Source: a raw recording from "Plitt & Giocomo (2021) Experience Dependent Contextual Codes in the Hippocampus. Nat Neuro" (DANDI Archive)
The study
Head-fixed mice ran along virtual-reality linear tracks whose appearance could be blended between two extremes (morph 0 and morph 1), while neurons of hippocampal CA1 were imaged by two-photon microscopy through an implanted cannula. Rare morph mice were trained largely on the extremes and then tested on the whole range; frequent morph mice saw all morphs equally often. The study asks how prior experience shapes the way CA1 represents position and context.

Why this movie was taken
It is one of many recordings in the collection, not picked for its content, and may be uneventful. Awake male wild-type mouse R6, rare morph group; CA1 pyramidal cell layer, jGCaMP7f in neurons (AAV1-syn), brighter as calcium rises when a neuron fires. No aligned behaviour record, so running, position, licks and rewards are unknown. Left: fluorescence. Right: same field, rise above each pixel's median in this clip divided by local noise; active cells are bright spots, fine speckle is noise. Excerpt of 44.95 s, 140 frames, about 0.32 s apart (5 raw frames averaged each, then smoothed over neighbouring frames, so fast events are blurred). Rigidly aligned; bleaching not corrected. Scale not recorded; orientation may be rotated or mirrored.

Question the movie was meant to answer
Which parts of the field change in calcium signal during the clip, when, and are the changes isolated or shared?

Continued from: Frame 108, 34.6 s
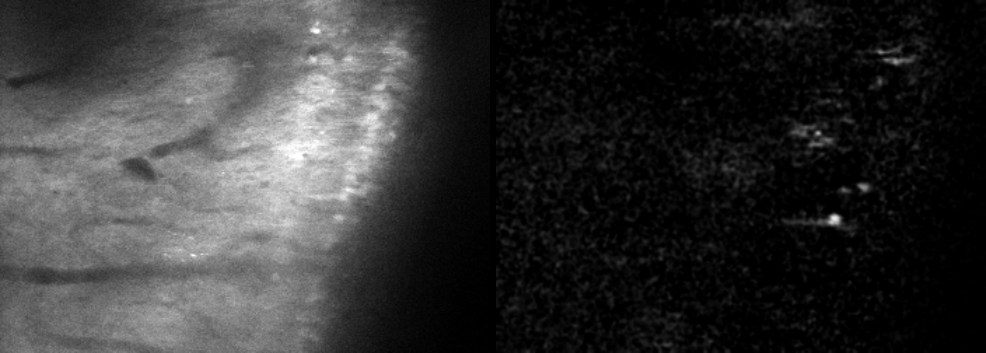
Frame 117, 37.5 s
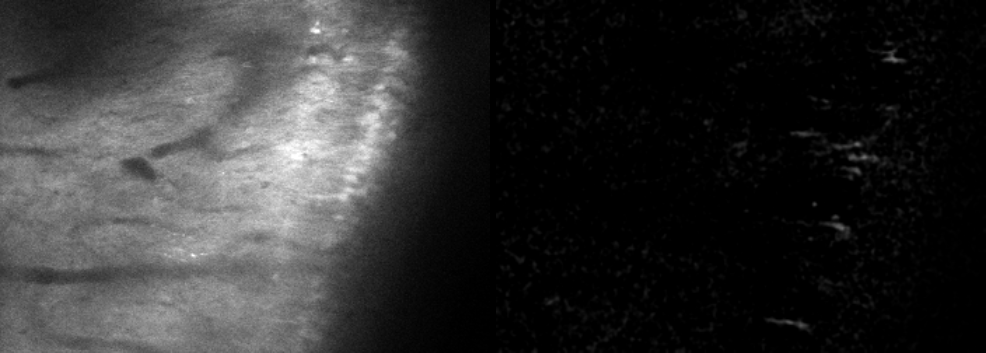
The forked neuron's long active period ends, and weaker activity spreads across several thin processes. Its soma, already declining slowly since about 26 s, is still bright at 34.9 s but loses most of its signal by 36.2–37.5 s, so firing probably stopped and calcium was cleared. The straight neurite beside it fades too, but because it follows the tapered neighbour that fired at 6.5–8.4 s, the shared fade does not show that they are one cell. By 37.5 s a thin oblique process is left in place of the round soma, which may be that neighbour. The two bodies above it, including the wedge neuron, fade as well.

The mid-band patch peaks near 35.6 s, then thins to a single process, while a converging pair of neurites above it appears and is mostly gone by 37.5 s. Short parallel processes then emerge nearer the outer band, one of them about where a compact body was active at 8–10 s. A separate process, far down near the lower band, strengthens from 36.5 s; it does not match the one active there at 8–10 s, so it is probably a newly recruited cell's dendrite.

The broad signal falls, returns briefly at 36.9 s and falls again, while the lower process persists, so its rise is not simply a field-wide brightening.

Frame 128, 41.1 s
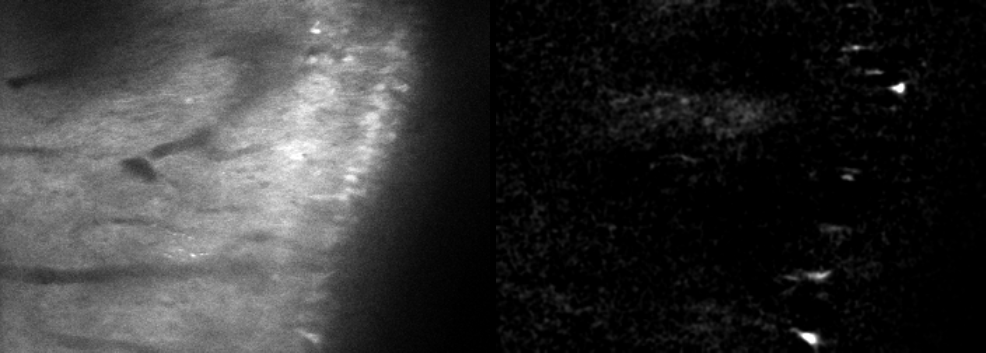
Two widely separated neurons become strongly active in overlapping periods, but they do not start together. A compact soma at the far lower end begins to gain calcium by about 38.5–38.8 s and is still climbing at 41.1 s, whereas one at the outer edge of the upper band appears only at 39.5 s and is near its plateau by 40.4 s. Both show in the fluorescence too. The different onsets and rise times favour separate drives; an overlapping shared input is not excluded.

Neuropil loads deep to each. A diffuse cloud deep to the upper soma builds from 39.5–39.8 s, close to that soma's own onset, and extends toward the band by 41.1 s, perhaps its out-of-focus apical tree, though a dark gap separates them. A weaker patch beside the lower soma appears by 38.8 s, about when that soma begins to rise, so the order of dendrite and soma cannot be told.

The earlier oblique process nearby had faded by then, so its parentage is unclear. A mid-band body brightens by 38.2 s, peaks near 38.8 s and then decays, while a tapered neighbour above the lower soma joins late, at 40.4–41.1 s. These cells were not among the early ones, so the resemblance to the first seconds has ended here.

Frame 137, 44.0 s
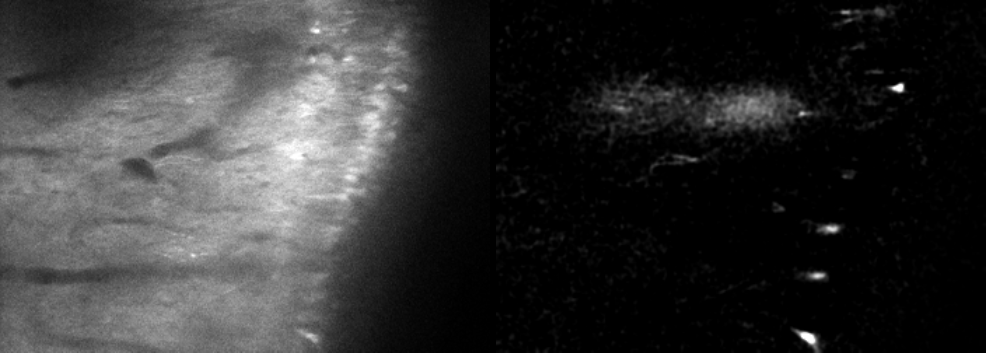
The column of upper neuropil keeps loading through a general dimming. Measured against the rest of the field, its band-facing part gains calcium steadily from about 40 s to 43.3 s and then levels off, while fine branches at its deep end gain fastest at 43.3–44.0 s. The quiet at 42.7 s and the rebound by 44.0 s are field-wide changes of about 3% that include the unlabelled vessels, so they make the loading look more sudden than it was.

A tiny bright spot appears at the band-facing end from 42.4–42.7 s and strengthens by 43.3 s, probably a dendritic trunk crossing the plane. It lies on the stem of the fork that filled at 0.6–1.3 s, and the column overlaps that fork's cloud, so the same neuron may be active again, filled by back-propagating or dendritic spikes. The spot sits off the line to the upper outer-edge soma, so that parentage now looks weaker despite their similar onset. Pooled input to many cells remains possible.

Below the column, a separate dendrite sharpens into a branched, curved process, probably another cell's.

Both widely separated somata remain active, and the lower one keeps a tapered proximal process. In mid-band, one body brightens by 42.0 s, while the tapered neighbour below loses its process but keeps a compact soma, fitting faster dendritic clearance. Fine processes near the top join late.

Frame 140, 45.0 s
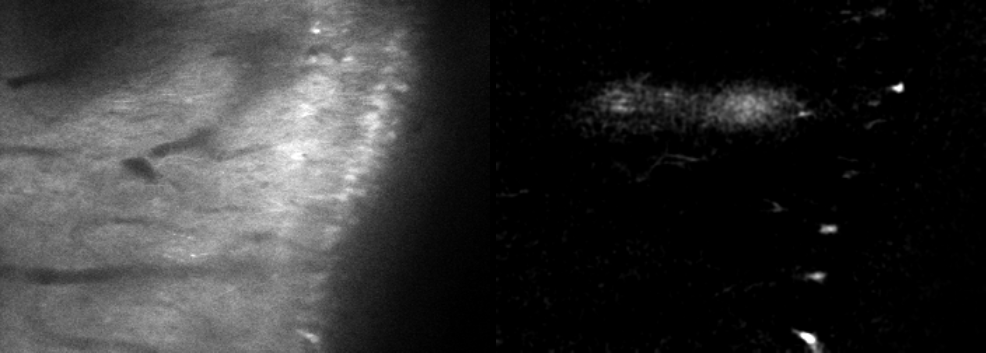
The upper neuropil column now holds its calcium instead of gaining more near the band, where loading had already slowed. The band-facing part stays bright and becomes slightly more compact, while fine branches at the deep end brighten a little further, to about 44.6 s. This could be proximal loading spreading into distal branches, or separate input to the deep end. The trunk-like spot persists, keeping a single out-of-focus apical tree plausible.

Neuropil on either side of the column stays quiet, so this activation is local. Below the column, the curved dendrite dims along its main stretch as a thin extension at its deep end becomes traceable, and the small V near mid-band shows longer arms. Calcium may be reaching finer branches, but a slight axial shift could reveal them too.

Both distant somata stay active, the mid-band body eases, and the fine processes near the top fade. The clip ends with individual cells on their own courses. Some of them, such as the wedge neuron, had been active twice in similar order, and the opening cloud and fork stem are probably among the structures lit now, while the brief field-wide fluctuations remain too uniform to count as shared firing.

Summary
CA1 pyramidal neurons fire from packed somata and extend dendrites into the neuropil; jGCaMP7f follows the calcium that firing or dendritic spikes let in. Here a sparse, changing set of cells was active. At 0–3.6 s a forked dendrite and diffuse cloud filled and declined. Activity then passed between neurons of the cell band, including close neighbours (4–14 s), and one mid-band cell stayed active for several seconds from 12.3 s. At 19–22 s a column of neuropil with a fine arbor loaded beside a forked neuron, whose soma gained calcium to about 26 s and stayed bright to about 35 s. An upper column loaded at about 20–23 s, near a tapered neuron active since before 16 s and a small body that rose with it. At 29–37 s several of the early band cells became active again in similar order, about 28 s after their first activity. Two distant somata then became active in overlapping periods (from 38.5 and 39.5 s), and another upper column loaded from about 40 s to 43–44 s and held to the end. Brightness also rose and fell by about 3–7% across the whole field, unlabelled vessels included, so these changes are not good evidence of shared input.

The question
Partly answered. Change is concentrated in single somata and dendrites of the cell band, in confined neuropil columns and in a few deep neurites. Most onsets are staggered and neighbours often behave differently (11.3, 20.0, 32.0 s), so strong activity is mainly individual. Some is shared: a column with the forked neuron (20.0–21.7 s), and two band cells, the wedge-shaped and the outer-edge one, that rose together twice (about 4–5 and 31–32 s). The two distant somata overlap but start about a second apart. The frames show when and where well, but not why: temporal smoothing blurs onset order, a brief blur at 30.7–31.4 s marks tissue movement, and without behaviour neither position nor context coding can be tested.

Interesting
1. The band's pattern of activity partly repeats, in the same order, about 28–29 s apart (0–11 and 29–39 s; wedge neuron at 4.9 and 32.7 s). In tracked recordings of this study, patterns recur at the interval between laps (about 12 s in one mouse, about 40 s in another recording of this mouse), so these may be place cells on two laps; CA1 pyramidal cells typically fire at specific locations (PMC12483510). The wedge neuron's repeat is clear; the lap explanation is moderately likely, since the match is only partial and running-linked focal shifts could add to it. Aligned position would test it.

2. Neuropil columns load with quiet neuropil beside them (20.0, 45.0 s). Each could be one neuron's out-of-focus apical tree, or pooled input to neighbours. Confined loading is clear; single-cell origin is moderately likely for the forked neuron and uncertain for the upper columns. The last column overlaps the opening cloud, and its trunk-like spot falls on the opening fork's stem, so that neuron was probably active twice, though not at the 28 s interval. Sparse labelling with volumetric imaging, tracing each column to its soma, would test this.

3. Dendritic compartments followed different courses: the forked neuron's soma peaked near 26 s, about five seconds after its arbor (20.4 s), and the upper column's ends brightened separately (22–25 s). Dendritic spikes before somatic firing, continued somatic firing that no longer filled the thin branches, or simply faster clearance in them could explain this. The differences are fairly clear, the mechanism unsure. Fast simultaneous soma–dendrite imaging, with local NMDA-receptor block, would separate them.

